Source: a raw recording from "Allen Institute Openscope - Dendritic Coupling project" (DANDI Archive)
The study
The authors image calcium at two depths of visual cortex in awake, head-fixed mice, free to run on a wheel, to ask whether coupling between apical dendrites and cell bodies depends on how well visual input matches predictions. Mice were habituated to Gabor-patch sequences and natural movies, whose patterns were violated in later sessions.

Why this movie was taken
It is one excerpt of many recordings, not chosen for what it shows; here the natural movies run only in their habitual forward direction. Male mouse 634402 (Cux2-CreERT2;Camk2a-tTA;Ai93, 133 days), lateromedial area (LM). GCaMP6f in layer 2/3 pyramidal neurons brightens as calcium rises with activity. Two-photon planes recorded simultaneously: left, nominal 27 µm, aimed at apical dendrites (may include upper somata); right, 165 µm, aimed at cell bodies. A bright cell can ghost at the same spot in the other panel. Clip 0 to 42.55 s, 160 frames, about 0.27 s apart. Movies: 'flower' 0.7–9.7 s, 'Touch of Evil' 10.7–19.8, 'flower' 20.8–29.8, 'worms' 30.8–39.8 and from 40.8 to the end, with 1 s blanks between. Running speed is listed as 0 throughout. Motion-corrected and denoised by the authors; 3 raw frames averaged per frame; fixed contrast set separately per panel, gamma 0.7; scale not recorded; view may be rotated or mirrored.

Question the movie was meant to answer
Which structures in each plane change brightness, when do they do so relative to the movies and blanks, and do changes in the two planes coincide?

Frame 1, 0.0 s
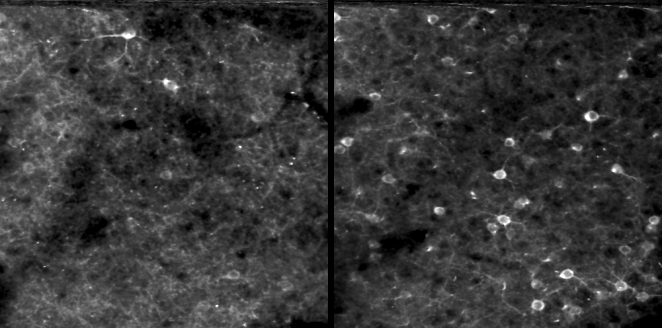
Layer 2/3 pyramidal neurons in LM, a higher visual area, receive feedforward visual drive mostly on their basal and proximal dendrites. Their apical tufts in layer 1 collect much of the feedback thought to carry context or predictions. Synaptic input, local dendritic spikes and back-propagating action potentials can all raise calcium in these compartments, and GCaMP6f reports this over hundreds of milliseconds. In this mouse line, field-wide imaging misses most isolated spikes (PMC8060029), so clear flares are probably bursts. The experiment asks whether tuft and soma rise together; here familiar forward movies provide a no-violation condition.

The excerpt opens late in a session, in the last 0.7 s of a blank, so it probably follows another movie and is not a rested baseline. The superficial plane is a mesh of fine neurites and bright puncta, interrupted by dark gaps that are probably blood vessels. Two bright cell bodies lie within it, one extending dendrites in the plane, so not all signal here is from tufts. The deeper plane contains scattered somata, many ring-shaped because GCaMP is largely excluded from the nucleus. Three faint superficial rings match the positions of bright deep somata, so they are probably ghosts rather than coupled activity. Some neurons are much brighter than others, but one frame cannot separate recent firing from high indicator expression; only changes over time will.

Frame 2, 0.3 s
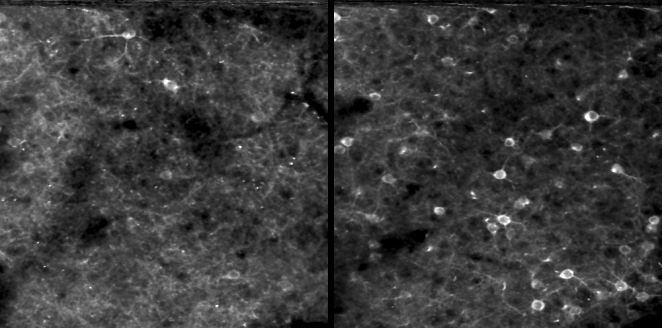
A weak, diffuse signal rises through the neuropil of both planes before the movie begins, while individual neurons mostly hold steady. The typical mesh is about 9% brighter than at the start in the superficial plane and 6% in the deep one. This could be shared weak synaptic and dendritic activity, for example with arousal, but a small focus shift or leakage between the planes would also move both together. The superficial neuron with in-plane dendrites goes the other way and dims at its soma, while its neighbouring bright soma holds steady. If the dimming continues, it would fit calcium clearing after earlier firing, since GCaMP6f signals fall over a few hundred milliseconds.

In the superficial neuropil, one punctum and a short neurite segment look slightly brighter, little more than the mesh around them. Such flickers need to grow beyond the mesh to count as local events. Most deep somata keep their brightness, so no tuft and soma are yet seen rising together. The steadily bright deep cells may owe their brightness to high expression or sustained activity.

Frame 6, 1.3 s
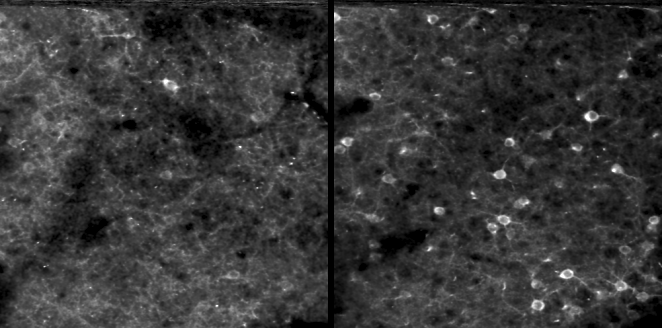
The diffuse neuropil signal peaks around movie onset and then subsides: it is about 16% above its starting level at 0.5–0.8 s in the superficial plane, 9% in the deep plane, and back to that level by 1.3 s. It began in the blank, so 'flower' did not start it. The superficial neuron with in-plane dendrites keeps losing signal at its soma and nearby dendrites, ending much fainter. This supports the reading that calcium is clearing after prior firing, while its steady bright neighbour argues against a field-wide cause.

A small group of superficial puncta and short neurite segments flares far more strongly than the mesh by 0.5 s, before movie onset, remains visible at 0.8 s and is nearly gone by 1.1–1.3 s. Such a brief, patchy rise fits calcium entering a few tuft branches or spines, through local input or a back-propagating spike in a cell whose soma lies elsewhere. Because it began in the blank, the movie did not trigger it.

In the deep plane, one bright soma in a tight cluster dims, while a neighbour in that cluster brightens at 0.8–1.1 s and is faint again by 1.3 s, probably a short burst close to onset. Neither has a clear superficial counterpart, and most somata stay steady, so tuft–soma coupling remains undemonstrated.

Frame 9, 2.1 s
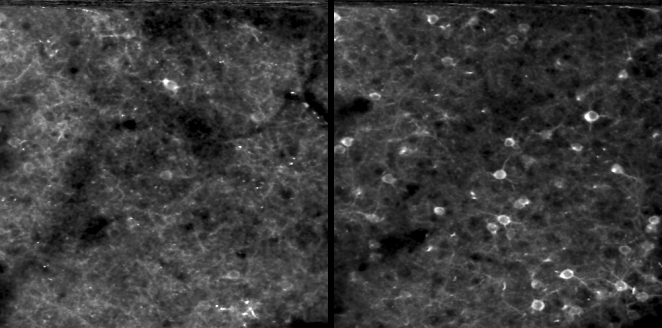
One layer 1 dendritic tuft, or a few overlapping branches, takes up calcium about 1.2 s into 'flower'. In the superficial plane, a compact patch of puncta and short branched segments near the field's edge lights up by 1.9 s and is brighter and more extensive at 2.1 s. Neighbouring branches rising together, while the surrounding neuropil stays nearly flat, suggest a shared regenerative event, either a back-propagating spike burst or a local dendritic spike. Scattered synaptic inputs are less likely to rise so synchronously.

No deep soma brightens clearly with it, but a short deep neurite does, rising at 1.9 s and nearly doubling by 2.1 s. It lies well to one side of the patch, so it cannot be a ghost. It may be the slanting apical trunk of the same cell, whose soma would lie outside the 165 µm plane; one coincidence could also be chance. The event cannot yet be tied to the movie; a repeat at the same point of another 'flower' showing would help.

The superficial neuron with in-plane dendrites fades slightly further, continuing its calcium clearance.

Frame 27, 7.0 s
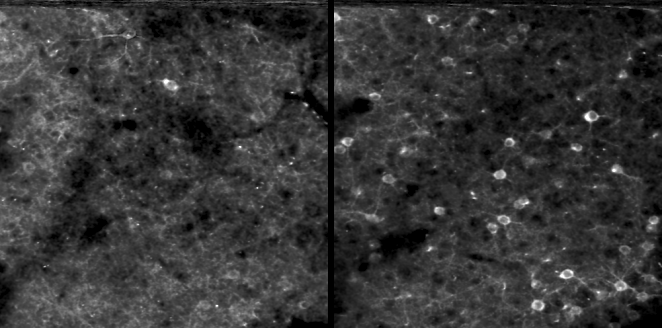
Several deep layer 2/3 neurons fire strong, brief bursts one after another through 'flower', with no surge across the population. A central deep soma saturates at 2.4–2.7 s, its proximal dendrites lighting up, and loses most of the signal by about 3.2 s. A soma near the field's edge bursts at 3.2–3.5 s, and a previously dim soma beside the brightest cell flares at 3.7 s. Another, at the edge of a soma cluster, lights up at 6.2 s and is faint again by 7.0 s. Superficial spots rise and fall exactly over the first three, best read as ghosts rather than coupling.

The superficial tuft patch near the field's edge is still bright at 2.4 s and gone by 2.9 s, so its calcium rise was brief, as expected for a short spike burst or local dendritic spike.

At 6.2–7.0 s the long, thin dendrite and side branches of the superficial in-plane neuron look more distinct, and its soma shows a ring outline. Their signal does not rise, however: the soma dims a little and the neuropil at both depths falls by roughly a tenth. Less background or a small focal shift explains the sharper outline better than dendritic spikes.

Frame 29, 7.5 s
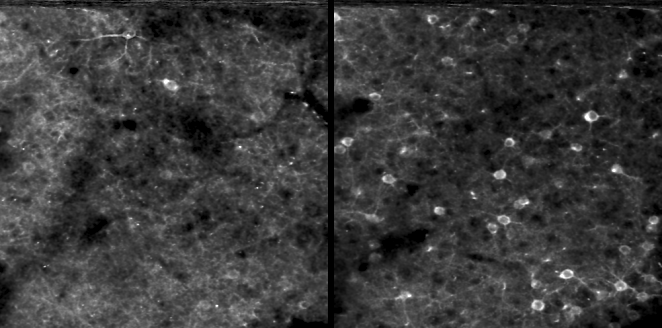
The superficial in-plane neuron begins to take up calcium, while the deep plane shows separate single-cell activity. Its long process, ring-shaped soma and side branches stay faint through 7.2 s, then brighten together by 7.5 s, the soma and processes by roughly a tenth to a third. This points to the start of renewed firing. The diffuse neuropil signal rises by about a tenth at both depths over the same frames, so weak shared input, or a small focal change, could account for part of it; the nearby bright soma barely changes. Because this cell body lies in the superficial plane, its dendrites are not evidence about apical tufts of deep cells.

In the deep plane, a small cell body or dendritic node near the lower margin brightens with its lateral processes at 7.5 s, and another soma brightens modestly. A third, small soma dims, consistent with calcium clearing.

None has a clear partner at the other depth, and single events at different positions do not establish coupling.

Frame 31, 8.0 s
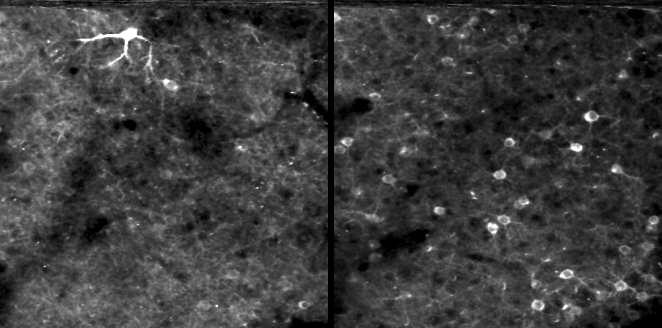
The superficial layer 2/3 neuron fires strongly about 7 s into 'flower', with a burst that fills its whole visible arbor. Its soma and dendrites jump in brightness by 7.8 s and rise further by 8.0 s, outshining everything around them. This is the neuron that was losing calcium when the clip began. Back-propagating spikes could fill its dendrites this way, but 0.27 s sampling cannot show whether soma or dendrite led.

In the deep plane, two somata brighten progressively to a peak at 8.0 s, while another and the small lower-margin cell with lateral processes dim, so activity remains sparse and mixed. Faint signals appear at matching positions across planes, under the superficial neuron and above one brightening deep soma. These are probably ghosts, not tuft–soma coupling. A repeat near 28 s would suggest locking to the movie.

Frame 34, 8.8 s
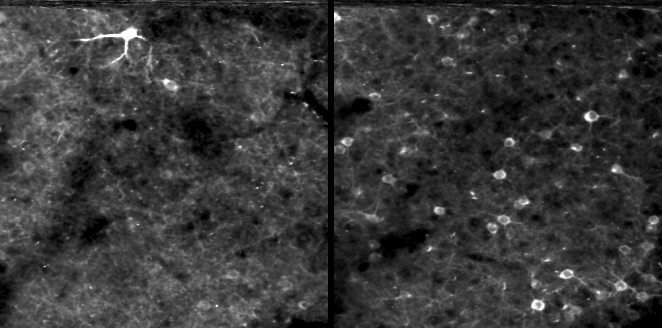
The superficial neuron pauses or slows its firing for about half a second and then fires again. Its side branches and thick dendrite peak at 8.0 s and fade through 8.3 s to 8.6 s, most clearly the branch nearest the steady bright neighbour, then brighten again at 8.8 s. The soma is at the top of the display range, but its faint ghost in the deep plane is not saturated: it falls by more than a third of its rise by 8.6 s and recovers most of that at 8.8 s. Soma and dendrites recovering together, with no matching jump in the neuropil, fit a second burst better than a focal shift. Fine processes fall furthest between the bursts, as expected where membrane is large relative to volume, so weakening back-propagation is not required.

In the deep plane, the two somata that peaked at 8.0 s drop sharply by 8.3 s and return to dim rings, as expected after short bursts. The superficial glow above one fades with it, leaving only a small punctum, which strengthens the ghost reading. A soma near the lower margin brightens by 8.6 s while its neighbour dims, so firing remains sparse and staggered rather than network-wide late in 'flower'.

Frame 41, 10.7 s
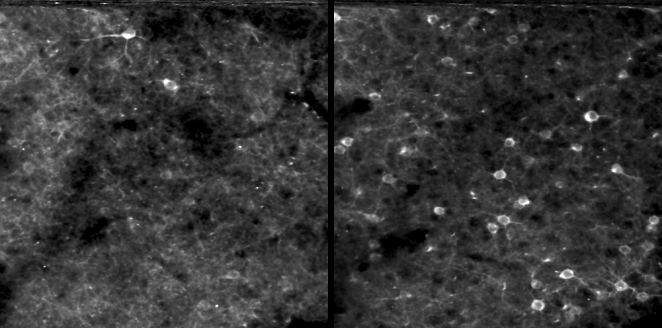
The superficial neuron ends its second burst and clears its calcium across the end of 'flower'. Its dendrites peak again at 9.1 s, then fine branches and the main dendrite fall by 9.6 s, just before the blank, and are near baseline by about 10.2 s. The soma is saturated, but its ghost in the deep plane holds up through 9.6 s and drops by about half at 9.9 s, so somatic calcium lags the dendrites. By 10.7 s the soma itself is no longer saturated but still clearly bright, consistent with slower clearance in the larger compartment. Because the dendritic decline began during the movie, its offset cannot be the sole cause.

In the deep plane, one soma in the central cluster fires a probable burst during the blank, bright at 10.2 s, peaking near 10.4 s and mostly faded by 10.7 s. A faint superficial ring appears and fades at the same spot, again best read as a ghost rather than tuft–soma coupling. The bright soma near the lower margin loses its signal by 9.1 s. Around 10.2–10.4 s the diffuse neuropil signal lifts by less than a tenth in both planes, so there is no clear population-wide response to movie offset.

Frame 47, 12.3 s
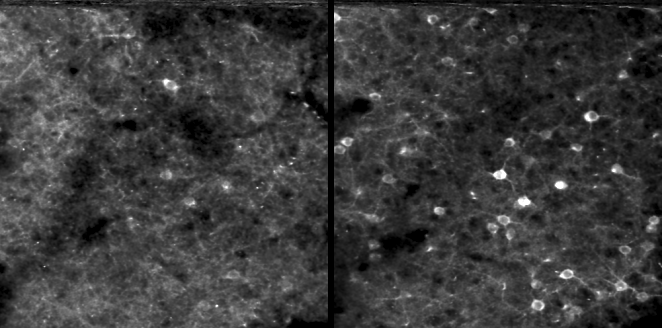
Three neighbouring deep-plane layer 2/3 neurons fire within about 0.3–0.6 s of each other, about 1.5 s into 'Touch of Evil', the clearest coincident burst among separate somata so far. All stay near baseline from 11.0 to 11.5 s, so this is not an immediate response to movie onset. Two rise together at 12.0 s and peak at 12.3 s: a nearly invisible cell, and the central-cluster soma that had burst in the preceding blank. The third, the central soma that saturated early in the first 'flower', joins at 12.3 s. Their bright processes are expected from bursts whose spikes invade proximal dendrites. A shared visual feature or recurrent input could recruit them together, but most surrounding cells stay flat, and this movie plays only once here, so stimulus locking cannot be tested. The neuropil signal also rises by a tenth or more at both depths, hinting at broader weak drive or a focus change.

Three superficial spots brighten at the same positions by 12.3 s. That one-to-one match indicates ghosts, not tufts coupled to their somata.

The superficial neuron with in-plane dendrites clears most of its somatic calcium by 11.5 s and fades further, with no renewed firing evident.

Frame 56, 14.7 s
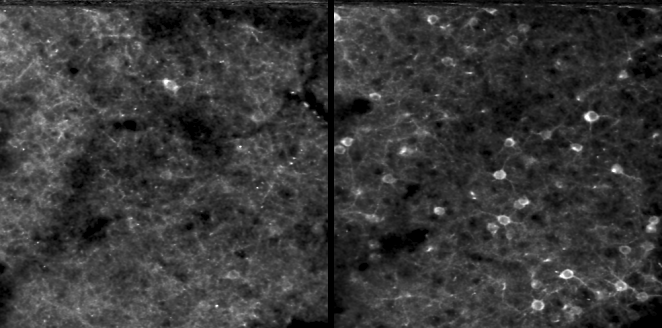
Activity passes from one small set of deep layer 2/3 neurons to others during 'Touch of Evil', without becoming population-wide. Two of the three coactive cells lose most of their signal by 12.8 s. The third peaks one sample later, at 12.6 s, and follows them down by about 13.1 s, so its apparent persistence is a slightly later burst. As they fade, a small ring-shaped soma near the field's edge brightens at 12.8–13.1 s and dims by 13.4 s.

Its neighbour, the edge soma that burst at 3.2–3.5 s in 'flower', is dim at 12.8 s and then fires a strong burst. The soma is saturated at 13.1–13.6 s, and a long dendrite fills with calcium, probably through back-propagating spikes. The dendrite has nearly vanished by 13.9 s while the soma is still bright, again fitting faster clearance in thin processes. This order could follow changing movie content, but does not show that one cell drove the next. The edge soma fires about 2.5 s into two different films, so film content alone is an unlikely explanation for both bursts.

A superficial spot rises and fades exactly over the bursting soma, and the earlier three spots fade with theirs, supporting ghosts rather than tuft–soma coupling.

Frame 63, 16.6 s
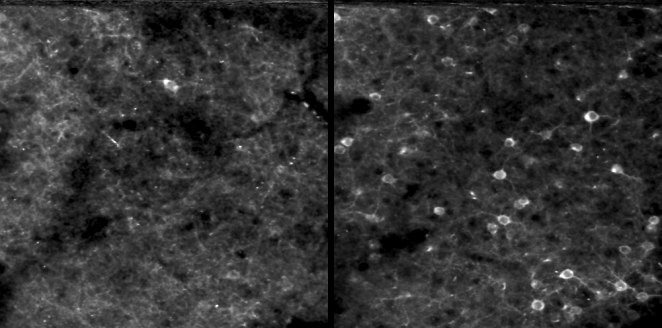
Superficial neurites take calcium in brief, separate local events midway through 'Touch of Evil', while the deep neurons are mostly quiet or clearing calcium. A few puncta flare at 15.0 s, fade at 15.3 s and are nearly gone by 15.5 s, just as a short nearby segment brightens; that segment is faint again by 16.1 s. By 16.6 s, a thin, straight process beside a dark, vessel-like gap brightens along its length, having been only faintly visible before.

These changes could be local dendritic input or spikes in separate neurites. GCaMP also fills axons, so the puncta may be boutons and the straight process an axon; none is securely an apical tuft. The last rise needs to persist or decay over later frames to be confirmed as an event.

In the deep plane, a few somata dim modestly, fitting recovery after firing, and none shows a clear burst matching these superficial events. Their parent somata may lie outside the plane, so this does not demonstrate uncoupling.

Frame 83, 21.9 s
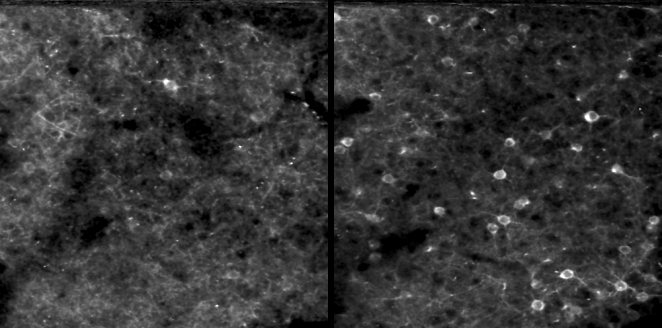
Superficial branches and deep neurites are active together twice late in 'Touch of Evil'. At 18.2 s the tuft patch that flared early in 'flower' lights up again and fades by 18.7 s, and the same displaced deep neurite rises and falls with it. A coincidence that repeats away from any ghost position suggests a tuft and its slanting apical trunk. At 19.0 s a superficial punctum and short segment flare with another short deep neurite, displaced in the same direction. The recurrence falls at a different point of a different film, so it is not locked to content. The straight process is faint again by 17.4 s.

A branching layer 1 dendrite, another apical-tuft candidate, then fires around the switch to the second 'flower'. Its two arms, meeting at a vertex, are faintly visible from 18.5 s. They brighten steeply within the blank, already intense at 20.6 s, peak near 20.9–21.1 s and are faint at 21.9 s. The burst therefore precedes 'flower' and cannot be an onset response; the end of the previous film or internal state may contribute. No deep partner flares with it.

In the deep plane, the soma that flared at 3.7 s fires again at 19.0 s and another at 19.3 s. A central-cluster soma bursts at 19.5–19.8 s, just before the film ends, with a superficial ghost directly above it.

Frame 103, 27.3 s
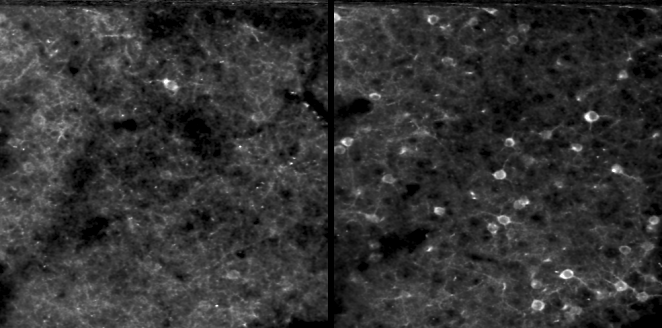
Somatic activity is sparse through the middle of the second 'flower', and first-showing bursts do not recur. The deep somata that burst about 2, 2.5 and 3 s into the first showing stay quiet at the matching times, and no comparable cluster-edge burst appears at 26.5 s. These neurons therefore seem not to be reliably driven by those moments of the film, or they respond on only some trials. The in-plane superficial neuron also shows no strong firing by 27.3 s, but its earlier surge falls slightly later in the sequence.

The forked dendrite finishes clearing its calcium, its long straight arm fading by 22.7 s and nearly gone by 23.8 s. A small star of neurites beside it persists, perhaps reflecting steady expression.

Superficial and deep neurites again flare in matched pairs. At 22.2 s two separate superficial puncta and one deep punctum rise and fall together. From 24.9 to 25.7 s two superficial segments near the lower margin and a short deep neurite follow the same time course. Each deep partner is displaced broadly as in the earlier pairs, so branches and slanting trunk of one cell are a plausible reading; ghosts would match in position. A smaller flare of this deep neurite at 8.6 s had no superficial partner, so weaker events may fail to spread.

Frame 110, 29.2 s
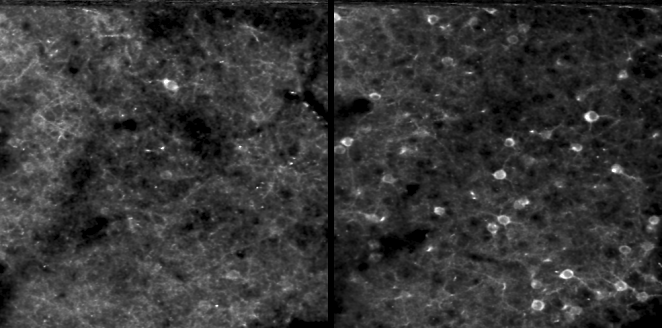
The superficial neuron that surged about 7 s into the first 'flower' does not repeat its burst. Its soma and dendrites stay faint through 27.8–28.9 s, the matching moments of this showing. The film's content alone therefore did not reliably drive that burst; spontaneous activity or internal state may have contributed, though two showings are few.

The superficial punctum and short segment that flared at 19.0 s do fire again. They appear weakly at 28.6 s, brighten sharply at 28.9 s and persist at 29.2 s. The same displaced deep neurite flares with them at 28.9 s and eases by 29.2 s, as it did at 19.0 s. Two events with the same pairing, away from any ghost position, make a shared cell more likely than chance, probably layer 1 branches and an apical trunk. A second, more distant deep process also flares at 28.9 s, as it did near 18.7 s, so shared network input is not excluded. The two events fall about 8 s into different films, so film content need not be the cause.

Beside the star-shaped neurites, a curved process, one arm of the forked dendrite, stands out a little from 28.4 s without a step in its signal; slow focus drift or weak activity could explain it.

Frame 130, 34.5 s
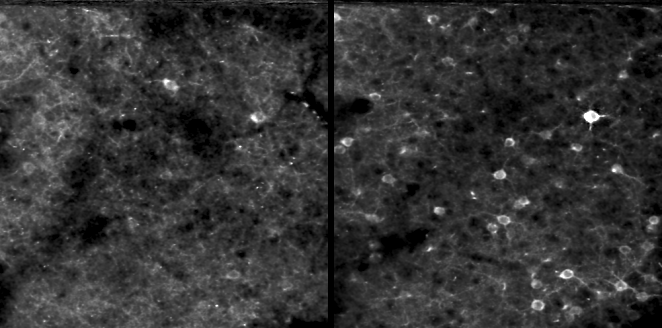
The forked layer 1 dendrite fires again between movies. Both arms are faint at 30.0 s, brighten steeply by 30.5 s, still in the blank, peak at 30.8–31.0 s and lose most of their calcium within about a second. A segment at the field's edge flares with them on both occasions, perhaps another branch of the same tuft. As before the second 'flower', the steep rise came some 0.4–0.8 s after a film ended and before the next began. Offset-related or transition-related input is therefore more plausible than a response to 'worms' itself, but the first film's ending drew no response. No deep soma or neurite flares with it, so its trunk and cell body probably lie outside the deep plane.

In the deep plane, the central-cluster soma that fired as 'Touch of Evil' ended brightens again at 29.4–29.7 s, just before 'flower' ends. A soma near the edge bursts during the blank, peaking at 30.0 s, and has faded by 31.0 s. The brightest soma, steady until now, fires strongly at 34.5 s, filling its proximal dendrites. Superficial signals directly above the edge cell and the brightest cell are best read as ghosts, not coupling.

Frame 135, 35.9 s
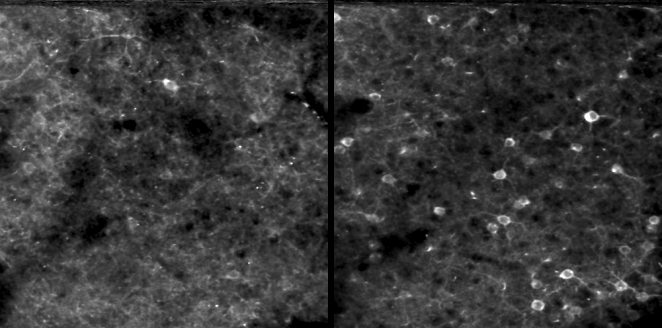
The brightest deep neuron stops its strong firing and clears calcium from its soma over about half a second. Its saturated cell body regains a dark nuclear ring by 35.1 s, then changes little while still bright, and its proximal dendrites fade. The superficial spot above it shrinks over the same frames and is barely visible by 35.1 s, confirming a ghost rather than a coupled tuft.

Meanwhile, a branched deep neurite flares at 34.8–35.1 s and is mostly gone by 35.3 s. Two short superficial segments flare and fade with it, frame for frame. As in the earlier pairs, the deep neurite is displaced to the same side, so it cannot be a ghost and may be the trunk of a cell whose layer 1 branches are the superficial segments. This pairing is seen only once here, so shared input or chance remain possible.

About 5 s into 'worms', the superficial in-plane neuron takes up a little calcium: its soma rises from 35.3 s, and its long, curved process and side branches stand out by 35.9 s. The neuropil at both depths rises at the same time, so a weak shared drive or a small focus change may contribute. The nearby bright soma shows no comparable rise, and no deep soma brightens with it.

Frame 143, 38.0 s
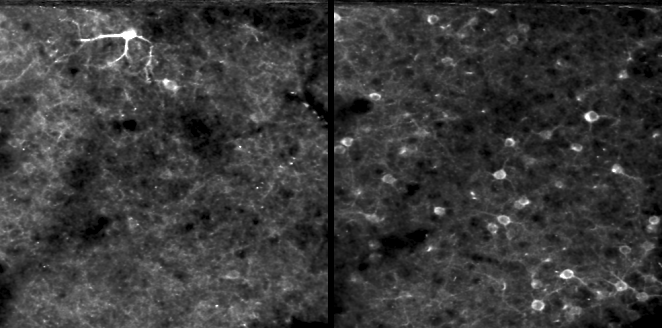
The superficial neuron with in-plane dendrites fires its second strong burst of the clip, about 7 s into 'worms'. Its weak rise at 35.3–35.9 s subsides by 36.4 s, and the soma stays a faint ring through 37.2 s. Soma and proximal dendrites then brighten at 37.7 s, and by 38.0 s the soma and thick branches saturate while a thinner, beaded branch fills toward the steady bright neighbour. Proximal calcium being clearer first fits spikes invading the dendrites from the soma, though the sampling cannot prove the direction.

The first burst came at a similar latency in 'flower' but failed to repeat there, so the shared timing may be chance, and internal state remains a plausible contributor.

In the deep plane, one of the three cells that fired together early in 'Touch of Evil' bursts alone at 36.4 s and fades over the next half second, with a faint superficial ghost above it. It therefore does not need its two partners to fire. The other somata stay mostly steady, and none bursts with the superficial neuron. Since this neuron's soma lies in the superficial plane, none would be expected from tuft–soma coupling.

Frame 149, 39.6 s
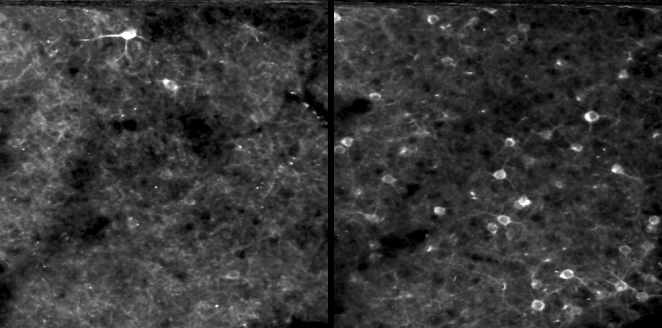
The superficial neuron stops its strong firing and clears calcium, starting from its finest dendrites. Its branches are fullest at 38.0–38.5 s. The thin, beaded one toward the steady neighbour then loses nearly half its added signal by 38.8 s and most of it by 39.1 s, while the thick proximal branches narrow and dim through 39.6 s. The soma is still near the display ceiling, but its unsaturated ghost in the deep plane peaks at 38.5 s and has only halved by about 39.3 s, so somatic calcium outlasts that of the branches. This order again fits faster clearance where membrane is large relative to volume. Unlike in the first burst, neither branches nor ghost rebound, so this was probably a single, briefer episode. The decline starts well before 'worms' ends at 39.8 s, so movie offset did not cause it. A short detached segment near the neuron fades over the same frames and may belong to its arbor.

In the deep plane, a central-cluster soma brightens at 39.3 s and more at 39.6 s, with a faint ghost above it. It is the neuron that burst in the blank at 10.4 s and in the trio at 12.3 s. This rise begins before the blank, so it does not follow movie offset in a fixed way.

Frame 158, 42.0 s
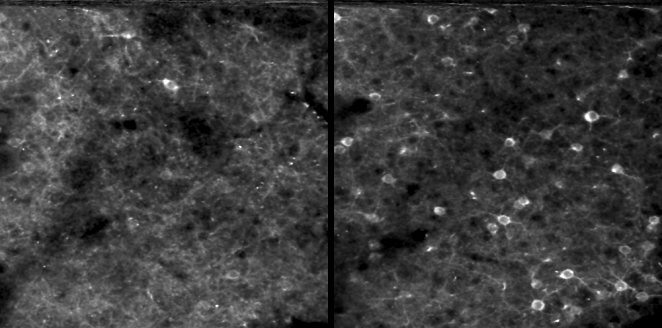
The forked layer 1 dendrite does not respond to the end or the restart of 'worms'. Its arms stay at baseline through the blank and to 42.0 s, so neither offset nor onset is a reliable trigger, and its two bursts between movies may reflect spontaneous activity or internal state.

A group of superficial puncta and short segments that flared just before the first movie flares again in this blank, rising from 40.4 s, peaking at 40.7 s and fading by 41.2 s. It did not do so before the second 'flower' or first 'worms', so any link to an expected movie start is weak. The diffuse neuropil signal rises slightly with it.

The superficial neuron clears calcium through the blank: its soma is no longer saturated by 40.1 s, and its side branches are faint by 41.2 s. The soma brightens again at 41.7–42.0 s, but so does the neuropil at both depths, by nearly a fifth in the superficial plane, while its thick dendrite and deep ghost stay flat. A focus change fits better than firing.

In the deep plane, the central-cluster soma has faded by 40.1 s, so its burst preceded the offset. The edge soma that fired in the first two films is briefly brighter at 40.1–40.7 s; another brightens at 41.7 s and dims by 42.0 s. At 42.0 s a short superficial neurite near the lower margin and a displaced deep neurite begin to brighten together.

